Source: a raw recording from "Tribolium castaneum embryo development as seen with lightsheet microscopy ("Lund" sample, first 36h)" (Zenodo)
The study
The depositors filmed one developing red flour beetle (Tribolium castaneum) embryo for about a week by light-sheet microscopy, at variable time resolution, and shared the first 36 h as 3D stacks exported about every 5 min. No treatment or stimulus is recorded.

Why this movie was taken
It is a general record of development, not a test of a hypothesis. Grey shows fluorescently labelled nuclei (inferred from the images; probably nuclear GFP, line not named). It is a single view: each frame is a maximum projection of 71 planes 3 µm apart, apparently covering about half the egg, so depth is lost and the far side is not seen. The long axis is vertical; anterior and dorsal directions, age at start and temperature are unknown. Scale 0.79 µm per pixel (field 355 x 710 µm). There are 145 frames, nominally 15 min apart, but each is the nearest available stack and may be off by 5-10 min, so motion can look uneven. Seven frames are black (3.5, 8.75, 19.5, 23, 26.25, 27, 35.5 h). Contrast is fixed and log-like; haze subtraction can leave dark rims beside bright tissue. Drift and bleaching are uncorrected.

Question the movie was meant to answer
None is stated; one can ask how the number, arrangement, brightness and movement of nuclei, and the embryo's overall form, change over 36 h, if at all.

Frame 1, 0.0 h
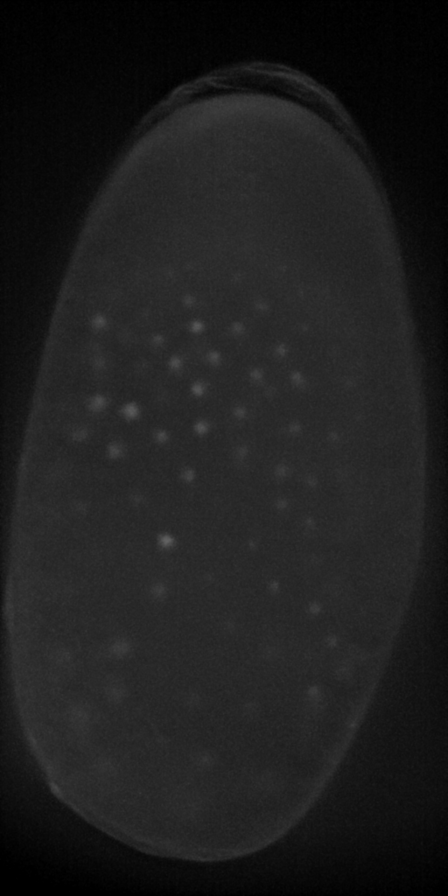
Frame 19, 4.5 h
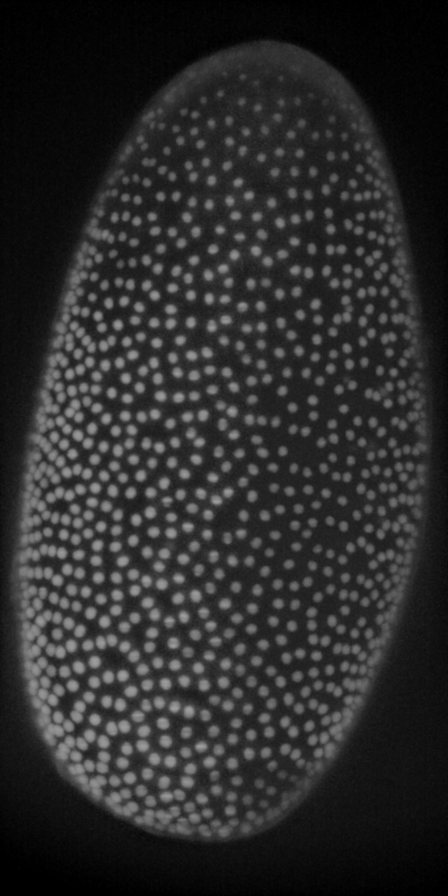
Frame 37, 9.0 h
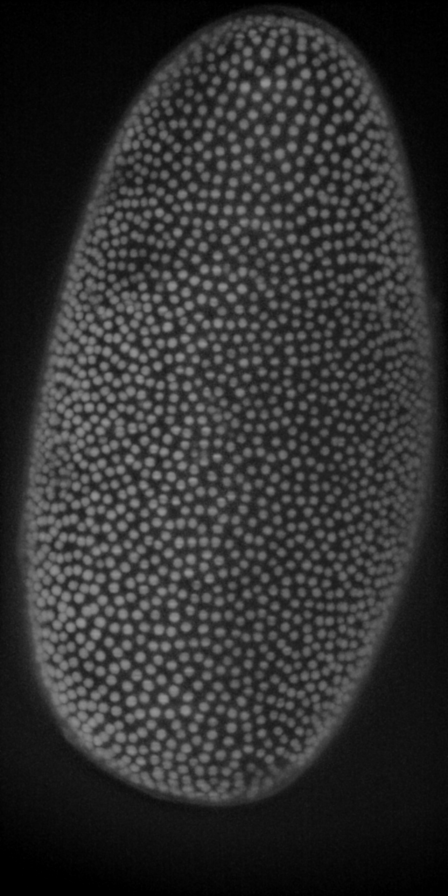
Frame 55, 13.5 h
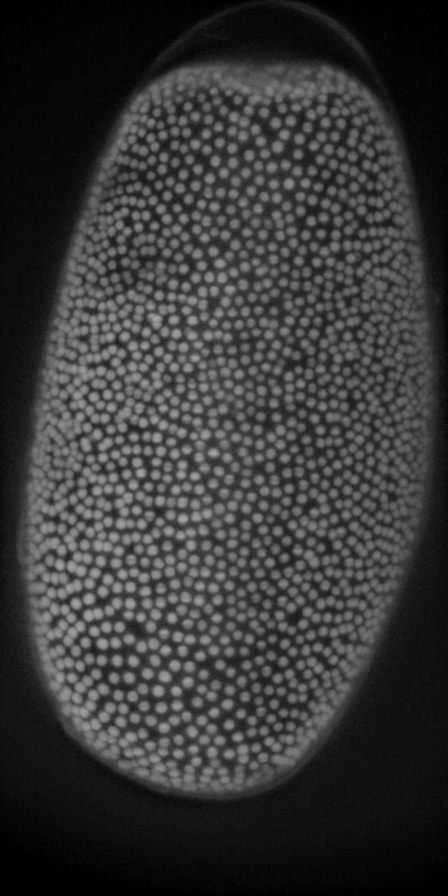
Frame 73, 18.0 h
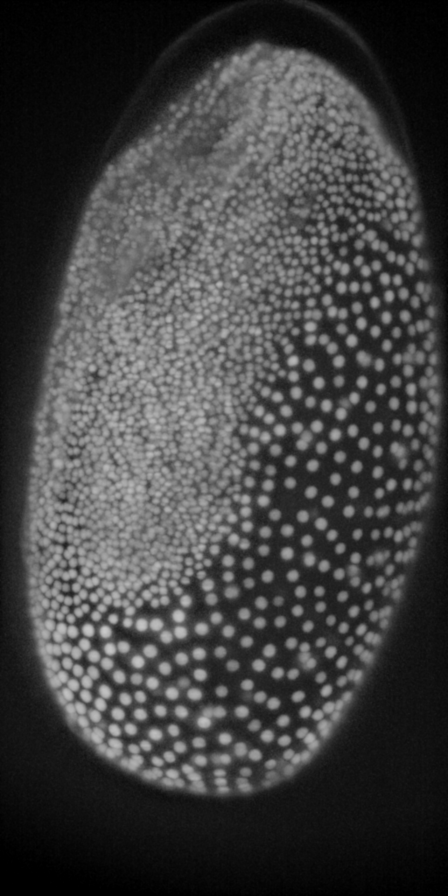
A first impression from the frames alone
Reporter released at mitosis disappears at 7.0 h but stays in sharply bounded hazy patches from 14.2 h, a possible indirect readout of cellularization. Seen: in the waves near 4.0 and 7.0 h the mitotic zone is almost as dark as the background. At 14.2 h small hazy patches appear, and at 15.2 and 16.2 h mitotic areas are clearly brighter than the cytoplasm around interphase nuclei, with abrupt, angular edges between individual nuclei. Established: a soluble nuclear reporter spreads when the envelope opens and can go only as far as its compartment allows. Inference: in the earlier waves it dilutes into shared cytoplasm or yolk, while by 14.2 h it is trapped in closed or nearly closed cells. This would place effective cellularization between about 8 and 14 h without a membrane marker, and would fit the switch from sweeping waves to patches. Higher reporter level, doubled nuclear density and rounding of mitotic cells are rival explanations.

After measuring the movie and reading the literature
Glow lost in early divisions, kept later
In one beetle embryo, dividing nuclei lost most or all of their visible surface glow at about 2 and 6-7 hours, but at about 15 hours roughly half or more stayed as haze where the nuclei had been, as expected, though not proven, if the shared cytoplasm had by then become separate cells.

What cannot be tested comes first: this is one embryo in maximum projection, without a membrane marker, a diffusion tracer or depth. Cellularization as the cause is an inference.

A soluble nuclear label escapes when the nucleus opens for mitosis, and how far it spreads depends on the cytoplasm open to it. In this Tribolium embryo the outcome differs strongly between divisions. Retained fraction, relative to the same tissue just before, exceeded 0.25 in 49 of 49 late hazy patches at 15.0-15.5 h and in 0 of 198 early blocks at 2.0 and 6.25-7.0 h. Patches recur between frames, so these counts describe one embryo and are not replicates.

Not every measure is as clean. A pessimistic baseline raises early retention to 0.11-0.22, and reversing an assumed background filter raises it to as much as 0.28, while late values become 0.69-0.91. The early label is thus mostly, not demonstrably entirely, lost from view. Late haze exceeded nearby internuclear gaps in 97 of 100 patches at 14.25-15.5 h, but by more than 5 units in only 83. Gaps around late patches rose by 1.4-8.7 units, which permits leakage.

The early loss is temporary: a posterior region fell from 69.9 to 42.0 and returned to 72.2 by 7.5 h, whereas the next six hours added only about 12 units. Re-import from a shared pool fits better than destruction and resynthesis, but was not observed directly. At 14.25 h single nuclei became local hazy spots among unaffected neighbours; the clearest decayed over 6-8 um. Smaller, denser nuclei later filled the hazy areas, consistent with division, although automatic counting could not confirm doubling.

Could the image processing have made this? It affects the numbers: log display, haze subtraction and projection all distort fractions. Late remained above early under every assumed tone curve and Gaussian width tried, but the actual filter and raw stacks were not available, and projection hides label moving into depth.

The best reading is that exchange with a common reservoir is restricted by 14.25 h. Full basal closure is not shown; furrows or a shallower cytoplasm would also serve. No convincing mitosis was found between 8 and 14 h to narrow the interval: four automatic hits looked like dim crowded nuclei, and brightness scatter showed no step.

The record does not discuss this. Benton 2018 already notes substantial diffusion of a nuclear-localised protein at divisions before the final uniform blastoderm. The paired measurement and single-nucleus haze may be new, but Benton 2013 and van der Zee 2015 could not be read. This is largely expected biology, usefully quantified.

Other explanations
1. Smaller or shallower mixing volume without closure (deep lateral furrows, separation from yolk, less periplasm, slow diffusion): main live rival, 0.3 as alternative or contributor. The projection cannot separate it.
2. More reporter and denser nuclei later: 0.04 as sole cause. Retention is relative to each tissue's own earlier level; 0.68 would predict about 57-65 at 6.25-7 h, observed 39-41 (a check plus arithmetic).
3. Processing (haze subtraction, log display): 0.03 as sole cause. It changes the size of the gap, but late stayed above early after inversion with three assumed background widths and three tone curves. The true filter is unknown.
4. Degradation and fast resynthesis early: 0.03; needs synthesis far above the later rate.
5. Longer mitosis, partial nuclear opening or a chromatin-bound reporter later: 0.05. Haze extends beyond the nuclear outline, against chromatin binding only.
6. Mitotic rounding: 0.05 as sole cause; may raise haze, does not explain early loss.

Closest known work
PMC6047830 (Benton 2018, opened, passages read), nearest: photoconversion was done at the final uniform blastoderm because earlier photoconversion led to substantial diffusion of NLS-tdEos during nuclear division. Same: species, soluble nuclear reporter, escape at early divisions. Differs: a Methods remark, without retained fraction or early/late comparison in the passages read. Left as possibly new: the paired measurement in one embryo and the single-nucleus haze.
PMC8843819 (opened): times completed cytokinesis in mouse two-cell embryos by GFP passage; same logic, different system.
PMC13313101 (opened in part): ant cellularization by LifeAct.
PMC7645651 (opened in part): Tribolium serosa; no such readout in passages read.
PMC9259616 and PMC13569860, opened in part: histone-based labels. PMC12705995: no match for searched words.
NOT READ: Benton et al. 2013 (PMC3930475, not in the open collection) and van der Zee et al. 2015 (seen as a reference). Either may already contain this.

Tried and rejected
Hazy-patch search 8.0-14.0 h for a mitosis that would date the change: 4 hits in 3 frames (9.5, 10.0, 10.25 h), at two places; on viewing, both looked like crowds of dim or out-of-focus nuclei persisting over frames, not hazy cells. So no convincing mitosis was found, but rare or brief ones between 15 min frames, at the margins, at the top pole (excluded) or in the black frame at 8.75 h could be missed.
Doubling count: unresolved, 151 to 153 then falling to 120.
Nuclear brightness scatter: relative 0.102 to 0.077 from 8 to 14.25 h, no step; already about 0.07 at 5-6 h. Does not support or date closure.
Gradient behind the early front: no accumulation beside it, -2.9 to +1.4 units.
Leak test: gaps around late patches rose 1.4-8.7 units, mixed with a rise in nuclei.
First attempt at the count returned nothing and was rerun.

